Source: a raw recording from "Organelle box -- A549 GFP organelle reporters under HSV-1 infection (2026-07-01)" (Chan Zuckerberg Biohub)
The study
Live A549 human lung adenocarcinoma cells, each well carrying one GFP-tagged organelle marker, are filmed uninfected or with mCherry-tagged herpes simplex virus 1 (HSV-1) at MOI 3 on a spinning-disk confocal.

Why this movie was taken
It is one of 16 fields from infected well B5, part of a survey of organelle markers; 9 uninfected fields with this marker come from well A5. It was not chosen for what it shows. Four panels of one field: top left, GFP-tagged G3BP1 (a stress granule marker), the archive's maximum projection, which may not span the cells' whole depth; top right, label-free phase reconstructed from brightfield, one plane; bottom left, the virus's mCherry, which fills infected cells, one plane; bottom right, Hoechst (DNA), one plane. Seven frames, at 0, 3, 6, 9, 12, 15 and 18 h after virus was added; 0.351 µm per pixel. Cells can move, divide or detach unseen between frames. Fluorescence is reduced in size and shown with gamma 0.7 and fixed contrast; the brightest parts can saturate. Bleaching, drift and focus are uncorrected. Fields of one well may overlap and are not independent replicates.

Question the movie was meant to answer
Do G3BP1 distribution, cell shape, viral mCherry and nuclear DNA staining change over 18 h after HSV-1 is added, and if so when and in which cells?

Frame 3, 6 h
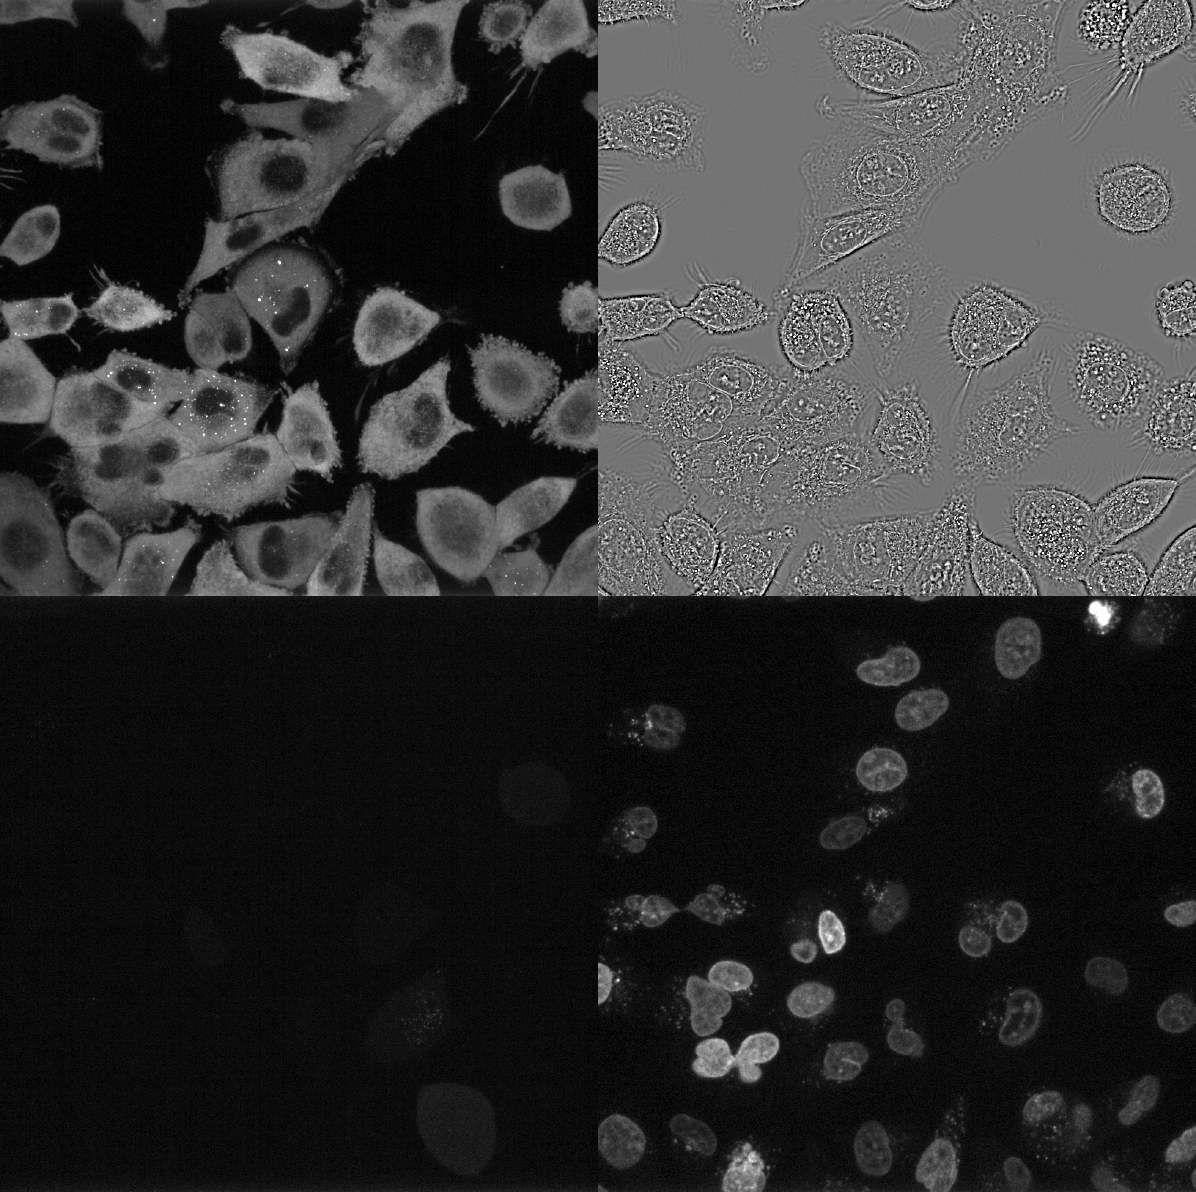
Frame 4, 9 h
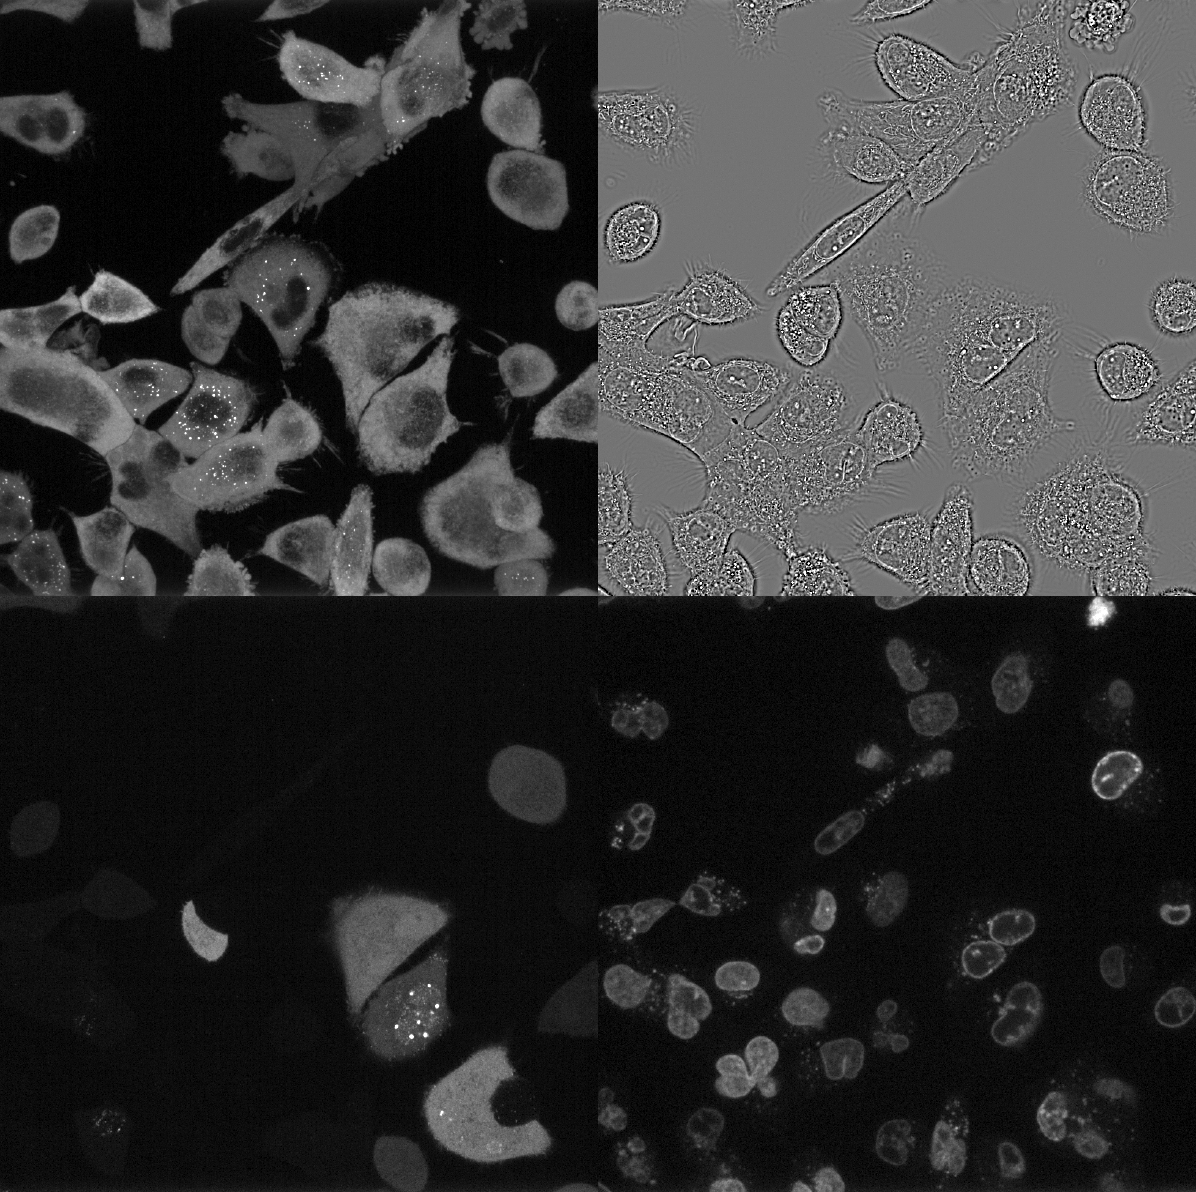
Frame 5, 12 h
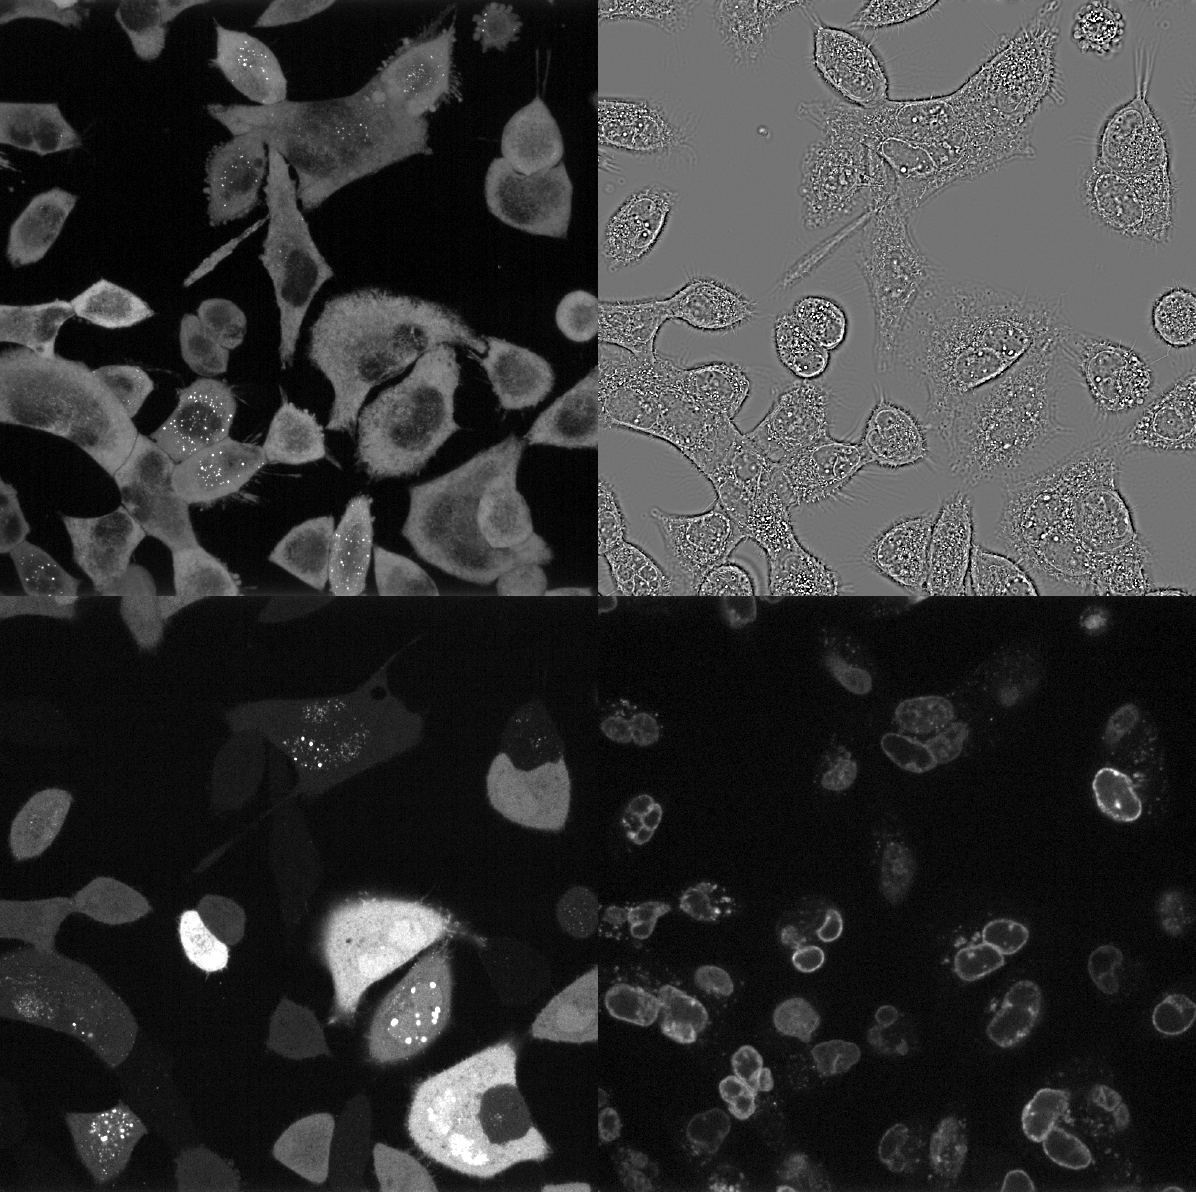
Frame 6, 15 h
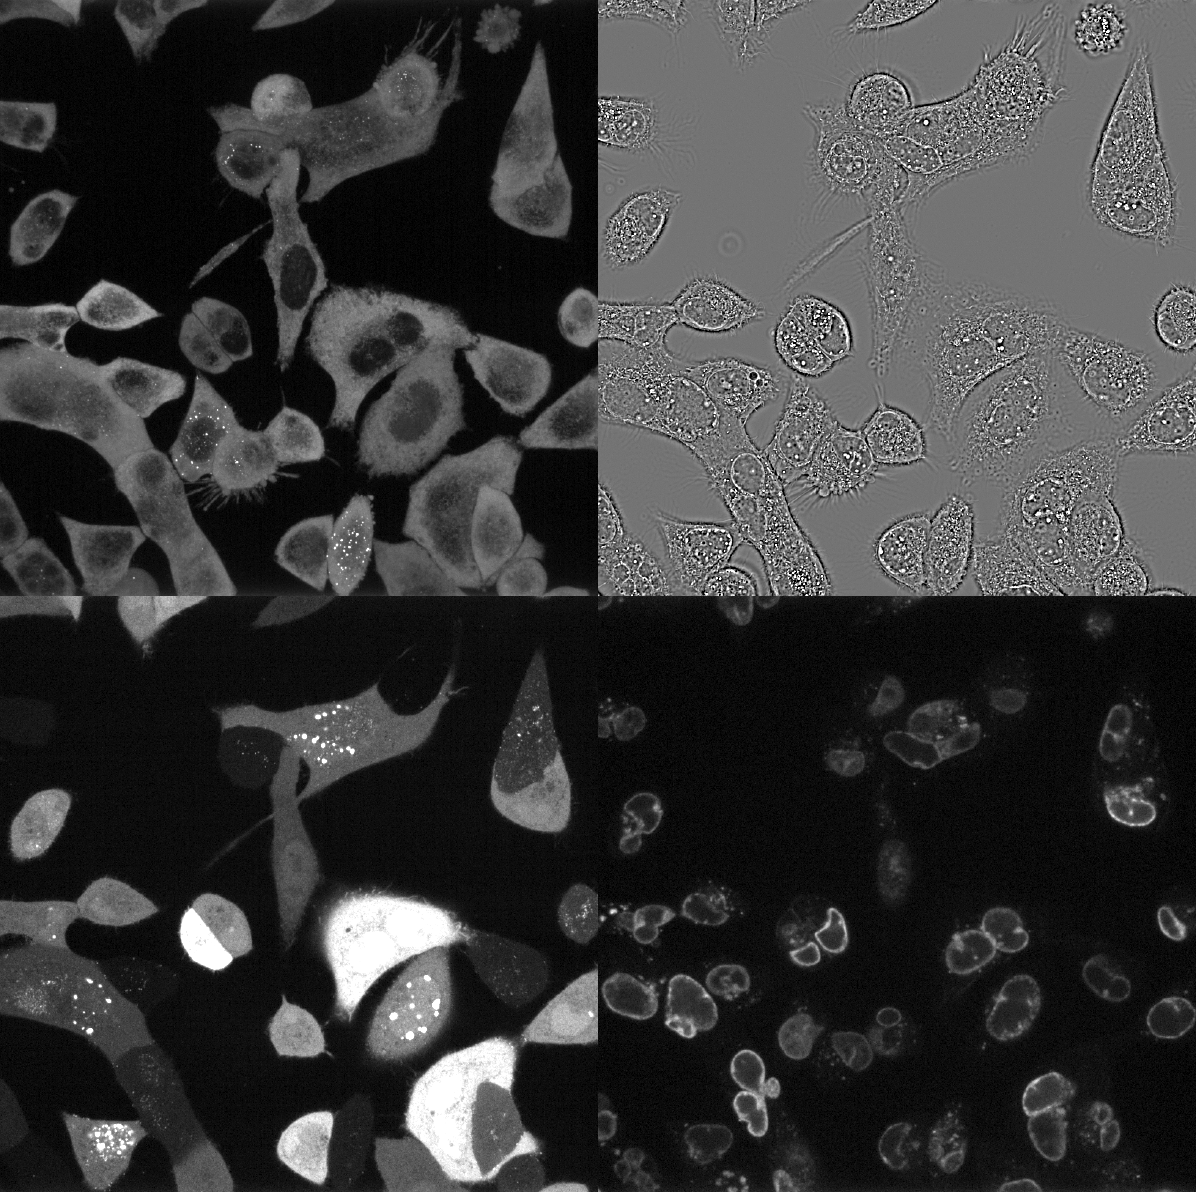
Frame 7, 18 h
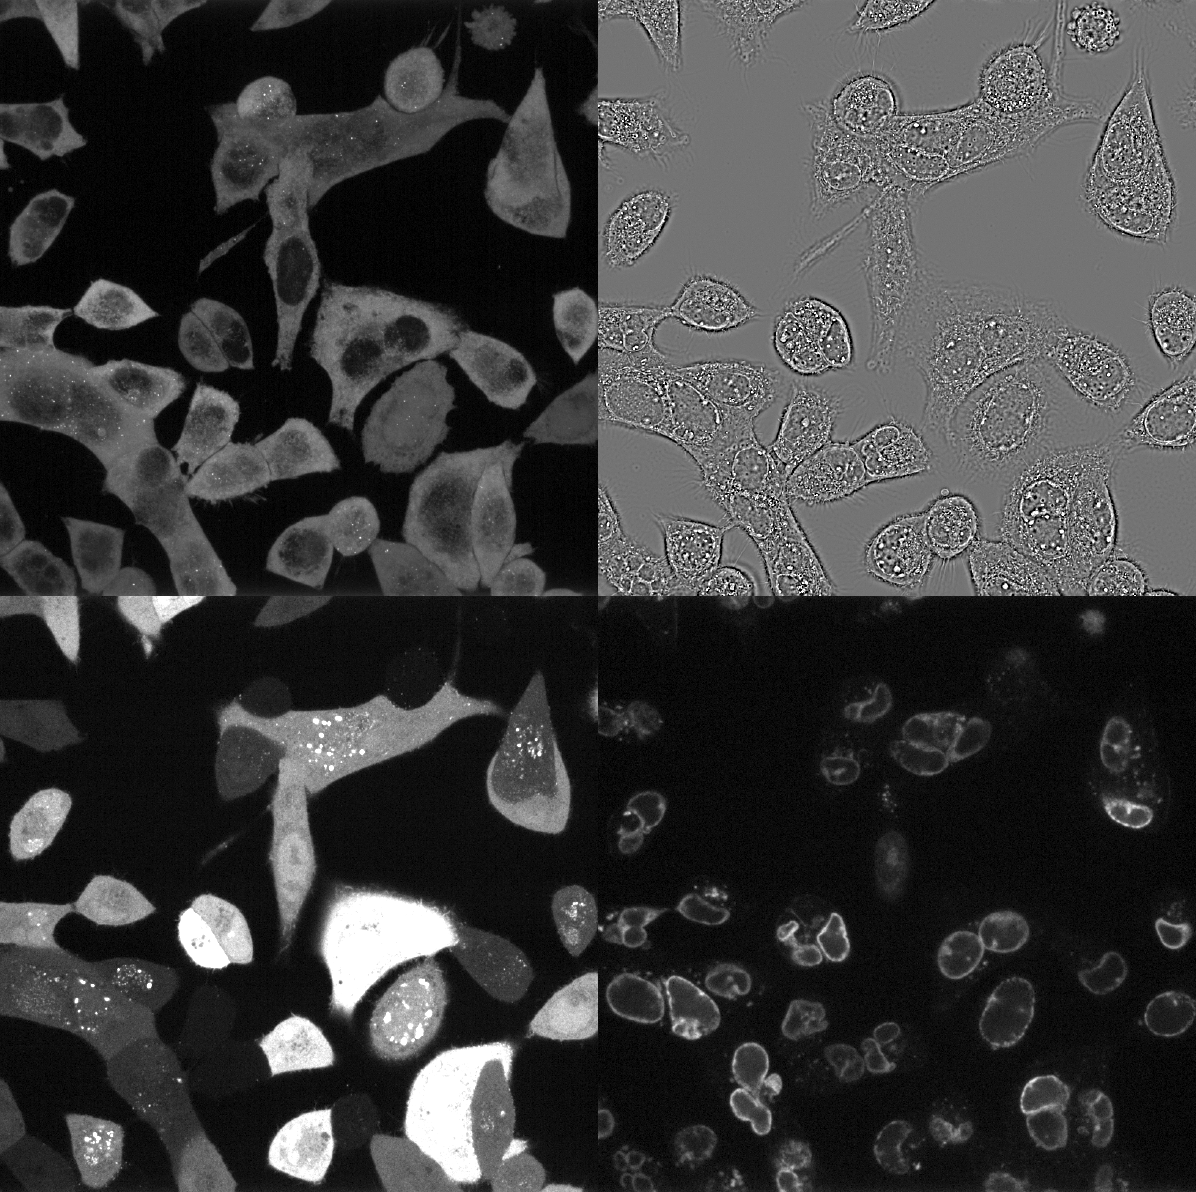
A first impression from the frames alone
G3BP1 enters the nucleus in two infected cells, while a brighter mCherry neighbour still excludes it. Between 15 and 18 h, nuclear G3BP1 in these two cells rises from about 0.4 of the cytoplasmic level to about equal, and the cytoplasmic signal falls (earlier measurement in the notes). The upper abutting cell has more mCherry yet still shows dark nuclear areas in G3BP1, so reporter level does not predict the change. The lower cell has nuclear puncta and slowed reporter gain, so advanced infection state may matter more. The DNA rim stays and mCherry is retained. G3BP1 is normally cytoplasmic, so inference allows altered import or export, selective leakage of the nuclear envelope, or loss of a cytoplasmic partner. Rounding or cytoplasm lying over the nucleus in the projection is the main alternative.

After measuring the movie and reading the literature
Stress-granule protein evens out across nucleus late
Late in herpes infection, in 5 of 127 followed cell intervals with clear viral signal, a protein normally kept outside the nucleus became evenly spread across nucleus and cytoplasm within three hours, while a neighbour with more viral reporter still kept it out.

The cause of this change is untested: these files have no z-stack, barrier reporter, lamin, death dye or check that the GFP tag is intact. What follows is what can be seen.

G3BP1-GFP normally leaves a dark hole at the nucleus. In both named cells the hole fills between 15 and 18 h. In the lower cell nuclear signal rose 69% and cytoplasmic signal fell 25%; in the right-edge cell +34% and -42%. Nucleus/cytoplasm ratios went from 0.45 and 0.42 to 1.02 and 0.96, while the upper cell, at the mCherry ceiling, stayed at 0.25 then 0.23. Same-frame neighbours did not change, so bleaching, focus or scaling do not explain it.

Could the maximum projection have produced it? In many rounded cells, yes. Two early hits of my criterion at low mCherry turned out to be a contracted and a rounded cell. The named cells stay spread and their cytoplasm dims. All five event nuclei are brighter inside than at the rim (1.08-1.19), which the two early hits are not; but 8 of 99 other high-ratio nuclei also show a two-sided dip, and the right cell shows only its inner side. Projection is therefore unlikely, not excluded.

The strict criterion, set after viewing, gives 5 of 127 linked pairs with high mCherry, 2 of 217 with low mCherry and 0 of 195 uninfected. From 9 h onward it is 5 of 119 against 0 of 101. Relaxing the cytoplasmic fall to 10% gives 6 of 127 and 6 of 217, so specificity depends on the threshold. Events occur in 2 of 3 other infected fields and 0 of 2 uninfected fields, one well each.

My preferred reading is a late loss of the nucleus-cytoplasm barrier for this protein, because the ratio stops near one, as mixing would give. EM describes dilated pores and impaired envelopes in HSV-1-infected Vero cells. Release from RNA complexes or cleavage of the tag remain open: the lower cell lost its cytoplasmic graininess by 15 h, before the nucleus filled.

High mCherry is not sufficient for the change. Nuclear mCherry puncta, seen in 2 of 5 event cells, are not required. Slower reporter gain is only suggestive.

The record has no paper. The nearest published result that I opened reports nuclear G3BP1 with ICP4/ICP0 in HSV-1-infected Vero E6 cells at 12 h, and capture by the homologous protein in pseudorabies virus. Here 89 of 136 nuclei of clearly infected cells at 15-18 h still have a ratio below 0.7. What remains as new is the abrupt, late, flat redistribution in a minority of live A549 cells, not found in ten searches. The archive's stacks should be checked first.

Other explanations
1) Release of G3BP1 from cytoplasmic RNA/protein complexes, or changed import/export, with an intact envelope (about 20%, untested). For: specks vanish at 15 h in the lower cell before equalisation. Against: no nuclear gain accompanied that loss.
2) Cleavage yielding a small diffusible GFP fragment (about 15%, untested; tag terminus unknown). For: flat distribution; lower summed GFP in the right cell (6.67e5->4.43e5, projection). Against: discrete GFP puncta remain or appear.
3) Capture by viral ICP4/ICP0 (about 7%). For: reported at 12 h in Vero E6. Against: at 15-18 h, 89 of 136 nuclei in cells with mCherry >=100 have N/C <0.7 and only 27 of 136 have >=0.85, some of them rounded; the distribution is flat, not compartment-shaped.
4) Rounding or overlying cytoplasm in the maximum projection (about 11% for the named cells; certain for many others). For: N/C >0.88 is common in rounded infected cells from 6 h. Two low-mCherry criterion hits proved on inspection to be a contracted and a rounded cell. Against: those two have no rim dip (inside/rim 0.98 and 0.74) while all five events have inside/rim 1.08-1.19; named cells remain spread by eye and their cytoplasm dims.
5) Mitosis (under 2%): uninfected mitotic cells have condensed Hoechst; event nuclei do not. Global bleaching, focus, drift or GFP saturation: same-frame neighbours do not change (cytoplasm 244->248, N/C 0.61->0.61; upper cell 285->282); GFP saturation under 0.001% of pixels at 18 h.

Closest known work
Nearest: PMC11998503 (opened). Same: G3BP1 in the nucleus in PRV infection and, with ICP0/ICP4, in HSV-1-infected Vero E6 at 12 h, MOI 1 (Fig. 2D by its caption; figure not seen). Differs: fixed cells, PRV colocalisation increasing through infection and later in replication-compartment-like regions. Left as new: an abrupt late change to a flat distribution in a minority of live A549 cells.
PMC6584977 (opened in part). Same: nuclear pore and envelope impairment in HSV-1-infected Vero cells, mostly at 12-16 h. Differs: fixed-cell EM and super-resolution; the passages read follow no cytoplasmic protein.
PMC13431489 (opened in part): G3BP1 in STING signalling in HSV-1 infection; passages read do not report nuclear entry.
PMC3814595 (opened in part): review of viruses and pore selectivity; no such event in passages read.
PMC10476967 (abstract opening only): caspase pore trimming with cytoplasmic proteins accumulating in nuclei; no virus.

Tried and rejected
N/C alone as detector: rejected; rounded or out-of-focus nuclei exceed 0.88 in infected and sometimes uninfected fields.
Low-mCherry hits of the strict criterion, 2 of 217 (main 3-6 h; B_5_15 0-3 h): inspected, contraction and rounding, no rim dip.
Rim dip is not unique to events: 8 of 99 other high-N/C nuclei show it, including small or low-mCherry ones. It was a check added after the first draft.
Reporter level: across 251 infected nuclei at 12-18 h Spearman -0.24 between mCherry and N/C; nuclei are not independent and the display saturates. All five events do have mCherry well above background, so 'does not predict' means only that high mCherry is not sufficient.
Nuclear mCherry puncta: present in 2 of 5 event cells by eye, so not required.
Slowed mCherry gain: 0.99, 1.11, 1.23, 1.34, 1.20, 5 of 5 below the non-event median 1.37 (quartiles 1.17-1.71, n=54), but three lie inside the quartiles. Suggestive only.
Nuclear swelling: 3 of 5 up (+15, +12, +10%), 2 of 5 down (-20, -11%). Not consistent.
Footprint/summed GFP failed by merging in the lower cell and B_5_15 (212,144).
A sandbox folder other8 that I had not opened was listed but not analysed.

